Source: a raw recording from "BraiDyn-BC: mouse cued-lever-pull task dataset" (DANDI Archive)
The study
Water-restricted, head-fixed mice learned over 15 sessions to pull a lever with the right forelimb within 1 s of a tone and hold it for a water drop. The collection was made to relate cortex-wide activity to movement and to behavioural change during learning.

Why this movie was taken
It is one excerpt of many, not chosen for its content, and may be uneventful. Male VGluT1-Cre::Ai162 mouse VG1-GC#61, awake, training day 10. Wide-field imaging through intact skull; GCaMP6s in excitatory neurons reports population calcium, not single cells. Olfactory bulbs top, visual cortex bottom, left hemisphere left. Left panel: blue-excited fluorescence, fixed contrast. Right panel: blue minus violet dF/F (reduces blood-flow signals; some remain on vessels), against each pixel's 25th percentile in the clip, -4.7% black to +22.1% white, so grey levels are relative. 199 frames, each averaging 9 raw frames (about 0.3 s), 0 to 59.4 s; fast events are blurred. Spatial scale not recorded. Tones: 3.8 s (pull too short, no water), 24.2 and 51.6 s (successful). Water: 24.6, 51.9 s. Licks: 4.5-5.2, 24.9-26.5, 52.2-53.5 s. Longer pull bouts: 4.1-5.5, 17.4-19.4, 24.4-27.8, 51.8-54.0, 57.7-59.0 s; brief pulls between. Load-sensor movement was also recorded.

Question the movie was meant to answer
Where and when does dorsal cortical activity change, and how does this relate to tones, pulls, licking, water and body movement?

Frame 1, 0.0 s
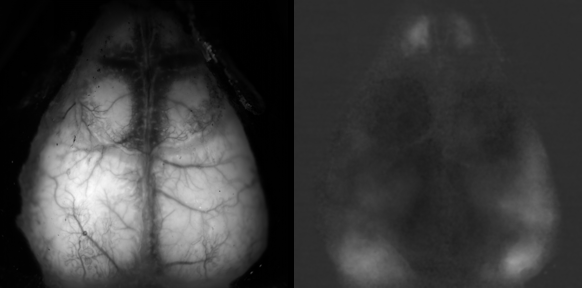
The excitatory neurons of the mouse's dorsal cortex and olfactory bulbs report their pooled calcium here through GCaMP6s, so each patch reflects many cell bodies and their processes, including the dense layer of dendrites and axons near the surface. From front to back lie the bulbs, frontal motor areas, limb, trunk and whisker somatosensory cortex, then retrosplenial cortex at the midline and visual cortex at the back. In a trained mouse, a tone should reach auditory cortex at the far lateral edge, while motor and somatosensory areas, especially in the left hemisphere opposite the right forelimb, drive and sense the pull; licking and wider body movement recruit further areas. The recording tests how these areas are engaged on day 10, after much practice.

Now, almost 4 s before the first tone, the cortex is unevenly active. Posterolateral visual cortex on both sides and both bulbs sit above their low reference level, as does the right lateral cortex, while frontal motor and retrosplenial areas stay near theirs. The right bulb is dimmer and its signal is damped, so its weaker rise need not be a real side difference. The motor network is therefore relatively quiet. The visual activity is probably spontaneous or arousal-related, and the bulb signal may follow sniffing, but one frame cannot separate these from visual input or odour.

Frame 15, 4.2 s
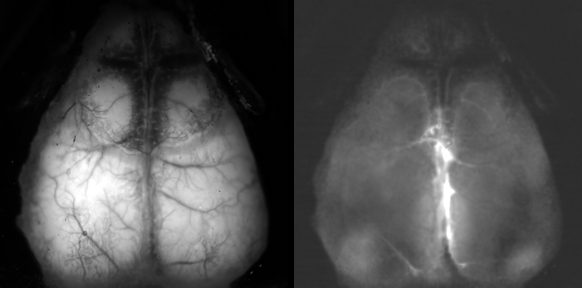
Around the first tone, the cortex shifts from patchy posterior activity to a broad, modest rise on both sides as the long pull begins. Before this, visual cortex brightened bilaterally by 0.6 s, activity spread weakly into parietal and somatosensory areas, then faded as lateral cortex dipped at 2.7 s. With no task event then and below-average body movement on the load sensor, this wave was probably spontaneous or state-related.

Retrosplenial cortex then rises ahead of the rest. Its paired strips are barely raised at 3.6 s but reach about 6-8% at 3.9 s, within about 0.3 s of the tone, while frontal and somatosensory areas are mostly still at 1-2%. A response to the tone is possible, but that frame also contains the start of the pull at 4.1 s. By 4.2 s, frontal and lateral cortex have risen to about 5% on both sides without a clear forelimb focus in the left hemisphere. Movement and arousal probably contribute; licking has not started.

The strongest signal follows the superior sagittal sinus and its joining veins, which contain no neurons. It goes from near reference at 3.6 s to saturating at 4.2 s, which suggests blood displacement or brain motion as the mouse tenses. Part of the retrosplenial rise beside it, and perhaps some of the diffuse one, may be contaminated.

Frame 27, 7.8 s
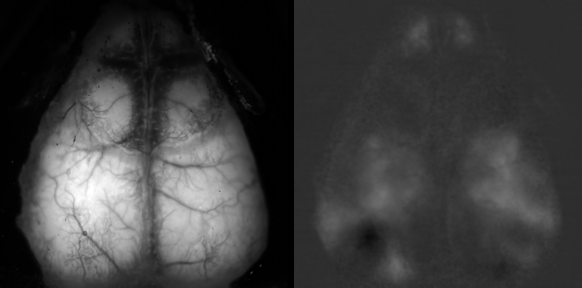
As the mouse pulls and licks, its frontal motor and lateral somatosensory cortex rise on both sides, and the load sensor shows nearly three times the session's average movement. At 4.8-5.4 s the strongest patch lies in left anterolateral somatosensory cortex, opposite the working forelimb (about 14%, against 11% on the right). That side bias fits forelimb drive and touch feedback, but licking (4.5-5.2 s) overlaps the pull and probably recruits mouth areas, so the two cannot be separated.

After both stop, activity retreats from the front. Frontal areas are near reference by 7.2-7.8 s, partly at the pace of GCaMP6s decay. Somatosensory-parietal cortex stays active, as does a band to the right lateral edge, while the bulbs rise by 6.0 s, perhaps with sniffing. Medial left visual cortex peaks near 7.2 s, then fades as a neighbouring patch falls below reference. With no listed task event, this is probably spontaneous, and the dip could be reduced firing or uncorrected blood signal.

The sinus stays very bright for as long as the lever is pulled, then drops abruptly at 5.7 s, just after release, supporting a movement-linked vascular or motion origin.

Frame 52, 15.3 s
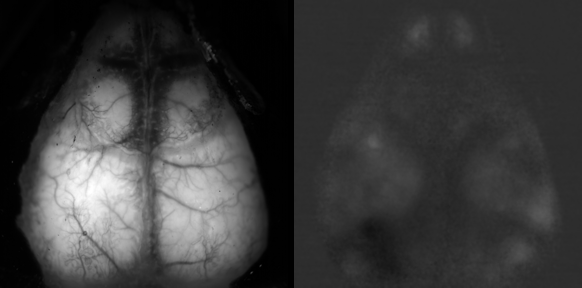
With no tone or lick listed, the excitatory network keeps cycling through mirrored patterns, and several of its rises fall close to brief lever pulls. Visual cortex on both sides rises by 9.0 s, then at 9.9-10.5 s nearly the whole dorsal cortex is mildly raised, including frontal areas. A brief pull is logged at 10.2 s, but the rise has already begun, so preparation, a wider body movement or arousal could contribute. The sinus brightens only weakly, at 9.6-9.9 s, and is fading while cortex is highest, so blood displacement explains little of it.

By 11.4 s most of that rise has gone, but visual cortex stays active. At 12.9 s, lateral somatosensory cortex (probably whisker or face areas) and paired frontal patches are raised, while medial somatosensory-parietal cortex and the bulbs fall below reference. Just after a pull at 13.1 s, medial and lateral somatosensory cortex lift on both sides, and the bulbs follow by 13.8 s. Limb and body sensation could produce this.

A small left anterior somatosensory focus stands out by 14.1 s, possibly forelimb-related. After another pull at 14.8 s, parietal cortex and the bulbs rise weakly again by 15.3 s, while left visual cortex dips where it was bright earlier. That reversal makes a fixed vessel artefact less likely, though slow blood signals remain possible.

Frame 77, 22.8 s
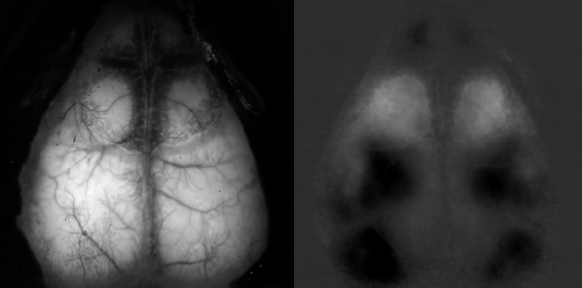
The cortex now moves from a posterior pattern to a strongly frontal one as the mouse goes from pulling to near-stillness, with no tone, water or lick listed. At 16.5-17.1 s visual cortex and paired retrosplenial strips are raised while the sinus is only weakly bright, so retrosplenial cortex can be active without the vascular surge. The uncued pull (17.4-19.4 s) starts with a weak, short sinus brightening (about 5%, far below the first trial), which suggests that the surge scales with bodily effort. Frontal areas stay near reference during this pull, while medial somatosensory-parietal cortex is raised on both sides by 18.6 s, more on the right. That bias argues against simple right-forelimb drive; trunk or hindlimb movement could contribute.

After release, activity shifts at 20.1 s to a right parietal-lateral patch and the bulbs rise. Both frontal areas rise together to a first peak at 20.7 s, ease, then strengthen anterolaterally through 22.8 s while somatosensory-parietal and visual cortex and the bulbs fall below reference. These mirrored, patchy dips do not follow large vessels, so reduced firing is plausible, though residual blood signal remains possible. No pull is logged after 19.4 s and body movement drops to about a tenth of the session average, so movement is unlikely to drive the frontal rise; quiet waiting or an internal state change fits better.

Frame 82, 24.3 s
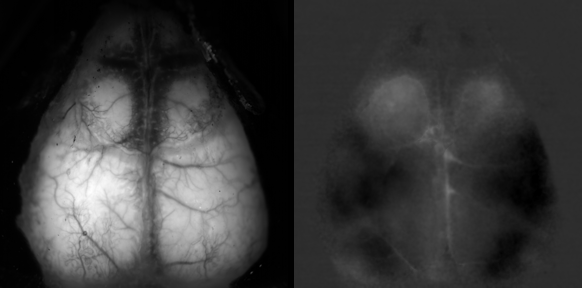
The frontal excitatory population is already quietening before the tone, while the mouse is almost motionless on the load sensor. Both frontal areas stay strong to 23.7 s, then about halve by 24.0 s, the right falling lower, so their earlier rise was only partly sustained up to the cue and looks less like steady preparation. The somatosensory dip meanwhile spreads laterally, most clearly on the right, and left visual cortex returns toward reference. Reduced firing as the network changes state is plausible, but slow blood signal could add to such broad dips.

At 24.3 s, with the tone just given and the pull beginning, the superior sagittal sinus and its joining veins brighten abruptly, as at the first tone, while lateral cortex stays low. This separates the vessel signal from any general cortical rise and strengthens the blood-displacement or brain-motion reading. It precedes licking, so tensing of the body at the cue and pull onset is the likelier cause. Retrosplenial cortex barely changes, which gives no support to an early tone response there. No clear auditory or forelimb response is visible yet; the slow sensor and frame averaging could hide its start.

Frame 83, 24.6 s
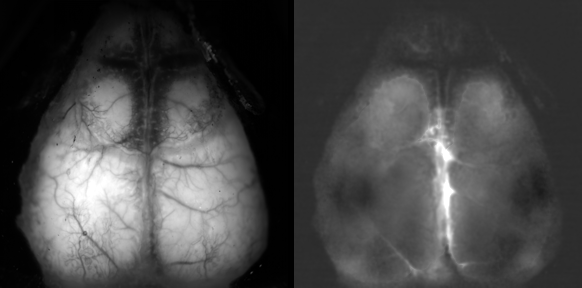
As the mouse pulls after the tone, the excitatory network reverses its lateral dip within about 0.3 s. Somatosensory, parietal and posterolateral cortex rise by about 4-7 percentage points on both sides, leaving two mirrored low foci in lateral somatosensory cortex. Frontal areas gain a similar 3-5 points and, starting higher, become the most active part of the cortex. There is no clear bias toward the left forelimb area, so this looks more like a broad movement or arousal signal than a focal forelimb command. Water is only now arriving and licking is not listed until 24.9 s, so licking is unlikely to have started it, though preparation for licking could contribute.

The sinus has surged far more than any cortex, with its joining veins and fine bulb vessels brightening too. Probably blood is shifting or the brain moving as the body tenses, and the vessel's dim baseline exaggerates its dF/F. The paired midline retrosplenial rise beside it therefore cannot be read safely as neuronal, and some of the diffuse rise may share this cause.

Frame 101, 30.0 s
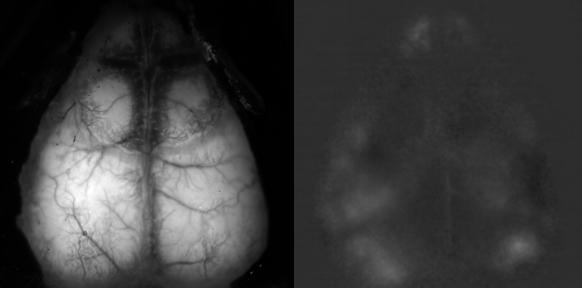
The rewarded pull recruits the excitatory network in a front-to-back sequence. Anterolateral frontal cortex peaks at 25.2 s (about 12%), with somatosensory and posterior cortex also up on both sides. Frontal areas then weaken while medial somatosensory-parietal cortex, probably limb and trunk areas, climbs to a peak near 26.7 s (about 15%). The licks end at 26.5 s, but the pull bout continues and body movement is at its highest so far, so postural and limb feedback fit better than licking alone. The response is nearly symmetrical, arguing against purely right-forelimb drive. The lateral somatosensory foci stay comparatively low. In running mice, limb cortex depolarises while barrel cortex hyperpolarises (PMC5883328), so this contrast may be part of a movement state.

The sinus is still saturated at the parietal peak, but it collapses by 27.3 s while parietal cortex keeps about 90% of its signal, so the vessel cannot account for the parietal response.

After release, activity shrinks to an oblique parietal-to-lateral band and is mostly gone by 30.0 s. The bulbs climb from 25.5 s, peak near 28.5 s and fade. A similar rise followed the unrewarded trial, so water is not required; sniffing is possible. Posterolateral visual foci emerge by 29.1 s with no listed event, probably spontaneous or state-related.

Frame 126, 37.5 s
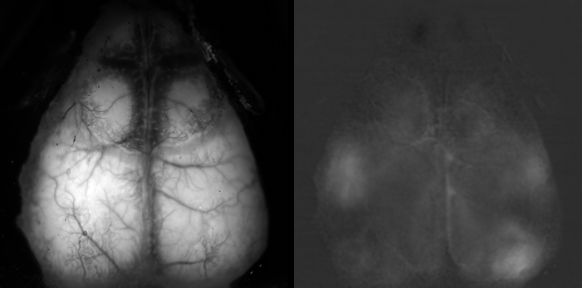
With no tone, water or lick listed, the excitatory network alternates between two largely mirrored patterns, and its somatosensory waves follow short pulls. Lateral somatosensory foci, probably whisker or face cortex, join the visual foci by 31.2 s while frontal areas stay low. After a brief pull at 31.7 s, somatosensory-parietal cortex rises on both sides by 31.8-32.4 s, and it rises again during a pull at 33.3-34.3 s. The bulbs follow from 31.8 s and stay up until about 33.9 s without reward; sniffing with the movement could explain them. The sinus and its veins brighten to about 9% at 31.8-32.1 s, without a tone, then vanish by 32.4 s while cortex is still active. The vascular signal therefore needs no cue and can accompany an uncued pull.

As this fades, the pattern flips by 36.3 s: lateral foci and frontal cortex rise, mainly on the left, while medial parietal cortex and the bulbs drop. This resembles 12.9 s, so it is probably a recurring network state, perhaps tied to whisking. Visual cortex becomes lopsided, the right staying strong while the left fades by 37.5 s, which argues against a purely global signal.

At 37.5 s, as another short pull begins, the sinus and joining veins brighten again, about 5%, and the faint midline and diffuse rise may share that cause.

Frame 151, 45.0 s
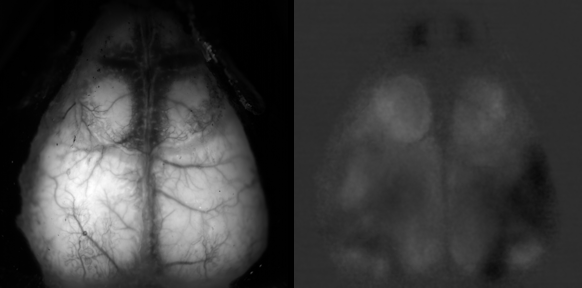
The excitatory network passes through a movement wave and a sharp visual burst before returning to a frontal state, with no tone, water or lick listed. During the short pull at 37.5-38.0 s, somatosensory-parietal and visual cortex rise on both sides to about 8-11% near 38.1 s, and the bulbs follow by 38.4 s. The sinus brightens at the pull but fades sooner than cortex, so most of this wave is probably neuronal. It is largely gone by 39.3 s.

At 40.2 s visual cortex on both sides jumps within one 0.3 s frame, to about 14% on the right and 10% on the left, with weaker retrosplenial and right lateral rises. Frontal cortex does not follow. No event is listed and the sinus stays dark, so a spontaneous synchronous burst, an eye movement or an unrecorded visual stimulus are possible. By 41.1 s both visual foci are below reference, and the right stays there until about 44.7 s. GCaMP6s decay alone would not undershoot; reduced firing after the burst is plausible, but undercorrected blood signal could contribute.

Medial somatosensory-parietal cortex rises briefly after pulls at 41.2 and 42.4 s, more on the right, and the bulbs rise with or just after it. Lateral somatosensory cortex dips by 43.8 s. By 45.0 s both frontal areas rise, slightly more on the left, as at 20.4-22.8 s. The load sensor again records almost no movement, so the frontal pattern may belong to stillness rather than cue preparation.

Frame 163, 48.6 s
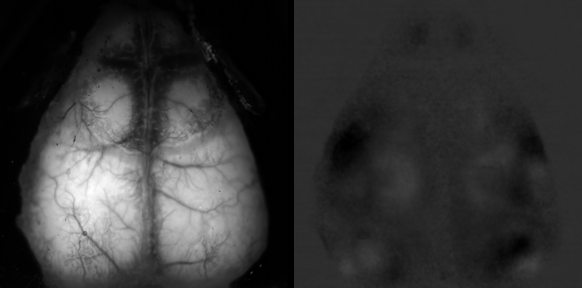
The excitatory network flips from its frontal pattern to a bilateral somatosensory-parietal one as the mouse moves again after about 2 s of near-complete stillness. Frontal areas and a left lateral somatosensory focus stay raised to 45.6 s, while the dip on the right moves from lateral to posterolateral cortex. By 46.2 s only the left lateral focus stands out. A brief uncued pull is logged at 46.5 s. Medial somatosensory-parietal cortex, probably limb and trunk areas, then rises on both sides by 46.8 s, peaking near 47.1 s (6-8%) as activity spreads to the lateral edges. Limb and postural sensation from this movement is the likeliest driver, with arousal a possible addition. The sinus brightens only faintly at 46.8 s and has faded by 47.4 s, while cortex is still high, so blood displacement cannot explain the wave.

The bulbs rise and fall with this wave, a little later, as they did after earlier short pulls, which supports a shared link to movement or sniffing.

By 48.6 s the wave is nearly gone, and anterolateral somatosensory cortex on both sides and right visual cortex lie below reference. Reduced firing is plausible, though a delayed blood response to the wave could contribute.

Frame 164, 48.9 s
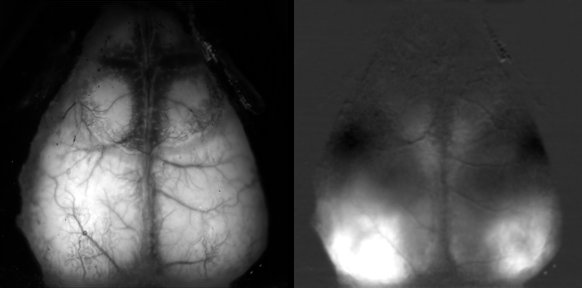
The excitatory neurons of visual cortex fire together, in the most intense and abrupt cortical event so far. Within about 0.3 s, posterolateral cortex on both sides jumps by some 20 percentage points from near or below reference, stronger on the left, where it saturates the dF/F scale. The rise spreads into neighbouring lateral and posterior parietal cortex, with a weaker one in midline retrosplenial and medial frontal cortex. Lateral somatosensory cortex stays low, so this is not a uniform lighting change. It resembles the weaker burst at 40.2 s, so visual cortex is doing this repeatedly.

The raw fluorescence also brightens there, and vessels cross the active tissue as dark lines while the sinus stays dark. The image shifts slightly, but that would not fill whole areas.

No task event or pull is listed and body movement is low, so limb movement is an unlikely trigger. An unrecorded visual stimulus, a spontaneous synchronous burst or an eye movement are possible; saccades drive mouse visual cortex partly through the pulvinar (PMC9534749). Interictal-like events occur in some GCaMP6 lines, but they are largest anterolaterally and typically absent in visual cortex (PMC5604087), so this site argues against that reading without excluding it.

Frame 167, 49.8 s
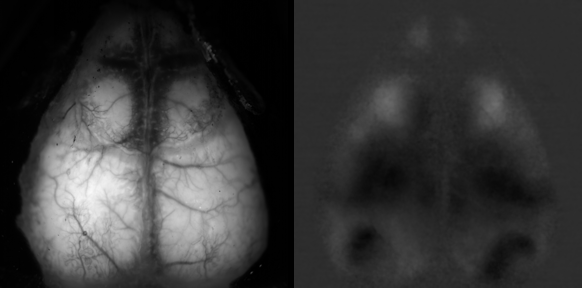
The burst in visual cortex is brief and spreads forward before the network swings into a low state. By 49.2 s the visual response is already falling, while both frontal areas, lateral cortex and the retrosplenial strips rise. The sinus stays dark, so this retrosplenial rise is easier to trust as neuronal than those at the tones. The order fits recruitment of frontal cortex through visual-retrosplenial-frontal connections, but a shared thalamic or arousal drive is also possible. The weaker burst at 40.2 s did not recruit frontal cortex, so the spread may depend on burst size.

The centre of each visual focus fades sooner than its surround and lies below reference by 49.8 s, as after the earlier burst. GCaMP6s decay alone should not undershoot, so inhibition or reduced firing after the burst is plausible, with delayed, undercorrected blood signal perhaps adding to it. Somatosensory-parietal cortex also sinks on both sides, although it barely joined the burst. Paired anterolateral frontal foci persist. The bulbs rise by less than 2% as parietal cortex falls, a small exception to their usual pairing. No task event is listed, body movement stays low, and the tone is still almost 2 s away.

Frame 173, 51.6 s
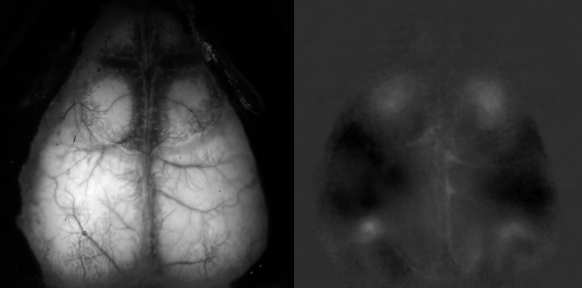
The excitatory network sinks into a deep lateral low after the visual burst, while the mouse is almost still, then meets the tone. Visual and somatosensory-parietal cortex fall further to 50.1 s while the anterolateral frontal foci strengthen, peaking near 50.1-50.4 s. Right visual cortex then rebounds first, to about 2-3% above reference by 50.7-51.3 s. The left recovers mainly as a small focus at its anterior edge, the side that burst harder staying lower for longer. That fits stronger post-burst suppression, though slow blood signal could add to it.

The parietal dip moves into lateral somatosensory cortex by 51.0-51.3 s as the frontal foci fade, much as before the second tone. Body movement averages about a tenth of the session mean here, as it did then and, lower still, in the frontal state near 45 s. Frontal activity with low somatosensory cortex may therefore mark quiet waiting rather than preparation for a particular cue.

At 51.6 s the sinus and joining veins brighten at a tone for the third time, before listed licking or water, as the pull begins. They also brightened at uncued pulls (31.8, 37.8 s), so tensing of the body fits better than the tone itself. The frontal foci rise slightly and the lateral dip eases, but no focal left forelimb response is visible yet.

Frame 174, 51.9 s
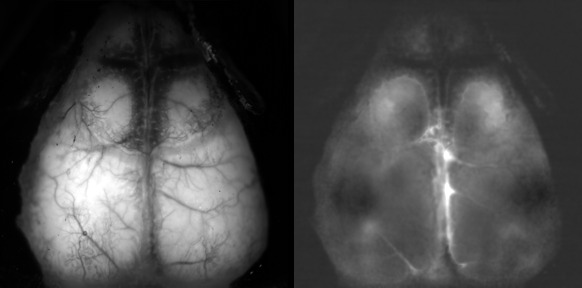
As the cued pull begins, the excitatory network again lifts out of its lateral low within one 0.3 s frame. Anterolateral frontal cortex on both sides gains most, about 9 percentage points, and reaches 12-13%. Somatosensory cortex gains nearly as much, but from below reference, so it reaches only about 4-5%; posterior cortex rises less, and two mirrored lateral somatosensory foci stay low. This closely repeats 24.6 s, so it looks like a reproducible component of the successful cued pull. Listed licking starts only at 52.2 s and water is just arriving, so neither probably triggered it, although preparation to lick could add to the frontal rise. No left forelimb bias appears.

The sinus and its joining veins surge far above the cortex, and thin bright rims outline the frontal areas. Rims at fixed borders suggest slight brain motion, with blood displacement probably contributing. The midline retrosplenial rise is therefore unsafe to read as neuronal, and part of the diffuse rise may share this origin; the patchy frontal foci, already present beforehand, are easier to trust.

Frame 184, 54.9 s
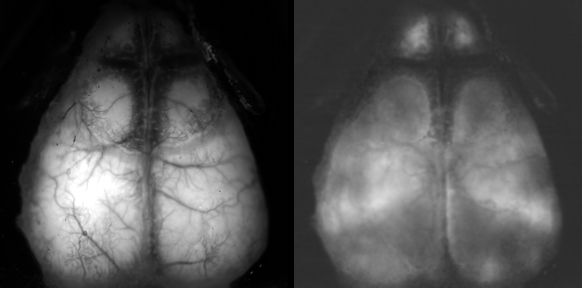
The excitatory network repeats the front-to-back sequence of the second trial. Anterolateral frontal cortex peaks on both sides by 52.2-52.5 s, as licking begins, then fades. Medial somatosensory-parietal cortex, probably limb and trunk areas, climbs through the pull, while the lateral somatosensory foci stay low until about 54.0 s, then fill in on the left and only weakly on the right.

After release at 54.0 s, left parietal cortex keeps rising to 54.9 s while the right levels off, and an oblique band grows about threefold on both sides, from parietal cortex to each lateral edge. Lingering GCaMP6s signal cannot explain that growth. Body movement stays at twice the session average after the lever is released, so postural adjustment or a grooming-like movement is a likely driver, with a change of state after the reward also possible. The near symmetry again argues against simple right-forelimb drive.

The sinus stays saturated through the pull and halves at 54.3 s, just after release, as in the first trial; in the second it fell shortly before the bout ended. Effort during the cued pull and licking probably sustains it. The bulbs rise from 52.8 s to about 10%, a third post-trial rise compatible with sniffing during movement.

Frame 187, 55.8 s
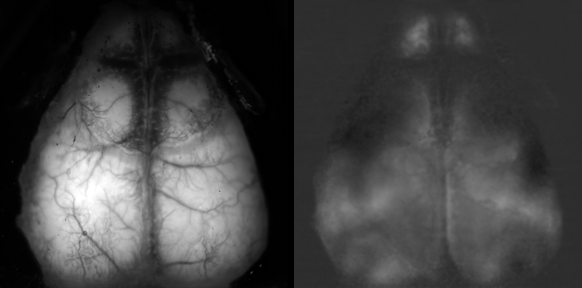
The excitatory network now shuts down from front to back after the rewarded trial. At 55.2 s the response is only slightly weaker, but by 55.5-55.8 s frontal and medial somatosensory-parietal cortex, probably limb and trunk areas, drop on both sides. The oblique parietal-to-lateral band narrows and lasts longest, as it did after the second trial's release. This repetition makes the band a likely late part of the post-trial response, perhaps reflecting continued body or whisker sensation.

Loss of firing followed by GCaMP6s decay could explain most of the fall. It cannot by itself take left anterolateral and right lateral somatosensory cortex below reference at 55.8 s; suppression is plausible, with delayed, undercorrected blood signal perhaps adding to it.

Small posterior visual foci persist or sharpen as the rest fades, again resembling the second trial, so they may be part of the post-trial state rather than purely spontaneous. The bulbs decline but outlast frontal activity, so they do not simply follow it.

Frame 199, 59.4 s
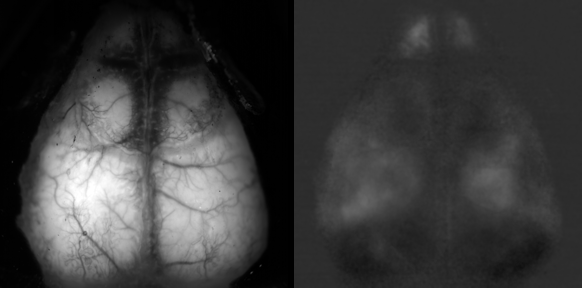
The excitatory network empties of its post-trial activity while the mouse is nearly still, then is re-engaged by an uncued pull. By 57.0 s the parietal-to-lateral band is nearly gone on the right, leaving a left lateral focus, while mirrored anterolateral somatosensory dips sharpen. No strong frontal foci appear here, so stillness alone does not produce the frontal state. The dips ease by 57.6 s, around the start of the listed pull (57.7-59.0 s).

From 57.9 to 58.2 s somatosensory-parietal and lateral cortex rise on both sides, with weaker frontal activity. The lateral part is stronger on the left, the medial part nearly equal. Forelimb drive could contribute to that bias, but such breadth suggests wider body movement or arousal. Most of it falls by 58.8 s, before the listed bout ends, so the signal seems to follow movement onset rather than sustained pulling.

After release, medial somatosensory-parietal foci remain, clearer on the right, as near 19.2 s. The sinus shows no surge, so a pull does not require the strong vascular signal seen at the tones. Visual cortex sinks below reference bilaterally; reduced firing is plausible, though delayed blood signal could contribute. The bulbs fade by 57.3 s, then rise moderately with the pull, again in step with parietal activity.

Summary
Excitatory neurons across the mouse's dorsal cortex work as connected, mirrored networks, and GCaMP6s reports their pooled calcium. Medial somatosensory-parietal activity rose and fell with body movement (correlation about 0.87 over 2 s periods) and followed even brief uncued pulls (31.8, 38.1, 47.1 s). When the mouse was almost still, strong frontal activity appeared three times (22.8, 45.0, 50.4 s), with somatosensory cortex below reference in the first and last. The unrewarded first trial brought a broad rise with a left anterolateral focus (4.8-5.4 s). Both rewarded trials lifted the cortex out of a lateral low within about 0.3 s (24.6, 51.9 s). Frontal activity then gave way to medial somatosensory-parietal activity, which shrank to a parietal-to-lateral band. Visual cortex burst on both sides at 40.2 s and more strongly at 48.9 s without a listed event, each time followed by an undershoot. Superior sagittal sinus signals, largest in the cued pulls but also present at some uncued ones, were probably vascular or motion-related.

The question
Partly. Successful cued pulls engaged cortex on both sides, from frontal to somatosensory-parietal areas (24.6-26.7, 51.9-54.9 s). The early rise preceded listed licking, so licking and water probably did not trigger it. Uncued pulls raised parietal cortex but gave weak frontal responses (17.4-19.4, 46.5, 58.2 s), suggesting that cue, licking or arousal adds frontal activity. Body movement explains much of the parietal signal, and movement outlasted the third pull together with that signal. Large changes also occurred without pulls (22.8, 40.2, 48.9 s), so task events explain only part of the activity. No clear auditory response or consistent left forelimb focus appeared; a retrosplenial rise just after the first tone (3.9 s) was not repeated ahead of the pull in the other trials. Tone, pull and body movement overlap within slow, averaged frames, and the load sensor is known only as 2 s averages. Water cannot be isolated, and three trials on one day cannot address learning.

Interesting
1. The visual bursts (40.2, 48.9 s) could be a response to light, an eye movement, spontaneous synchrony or abnormal excitability. The bilateral rise is clear, but its cause is unknown. Similar bursts occur in this mouse's resting recording on another day, so the task is not required, and interictal-like events in GCaMP6 lines are typically absent in visual cortex (PMC5604087). Electrophysiology with pupil, face and stimulus monitoring, plus mice without GCaMP, would help.

2. Frontal activity with low somatosensory cortex appeared in some of the stillest moments (22.8, 50.4 s; more weakly 45.0 s). This could be a quiet waiting state, with inhibition after the visual burst adding to the last one. The pattern recurred, but stillness near 57 s did not produce it, and I am only moderately sure that firing fell, because residual blood signal may contribute. Spike recordings with pupil and separate haemodynamic imaging could decide.

3. The olfactory bulbs rose during or after all three trials, rewarded or not (6.0, 28.5, 54.9 s), and after short uncued pulls, trailing parietal activity by roughly 0.3-0.6 s; they were low in the frontal states at 22.8 and 45.0 s. Sniffing that accompanies movement could drive them. The recurrence is clear, but the cause is not: locomotion also raises oxygenation in the bulb through respiration (PMC6893036), so residual blood signal may add. Respiration recording, and blocking nasal airflow, would test it.

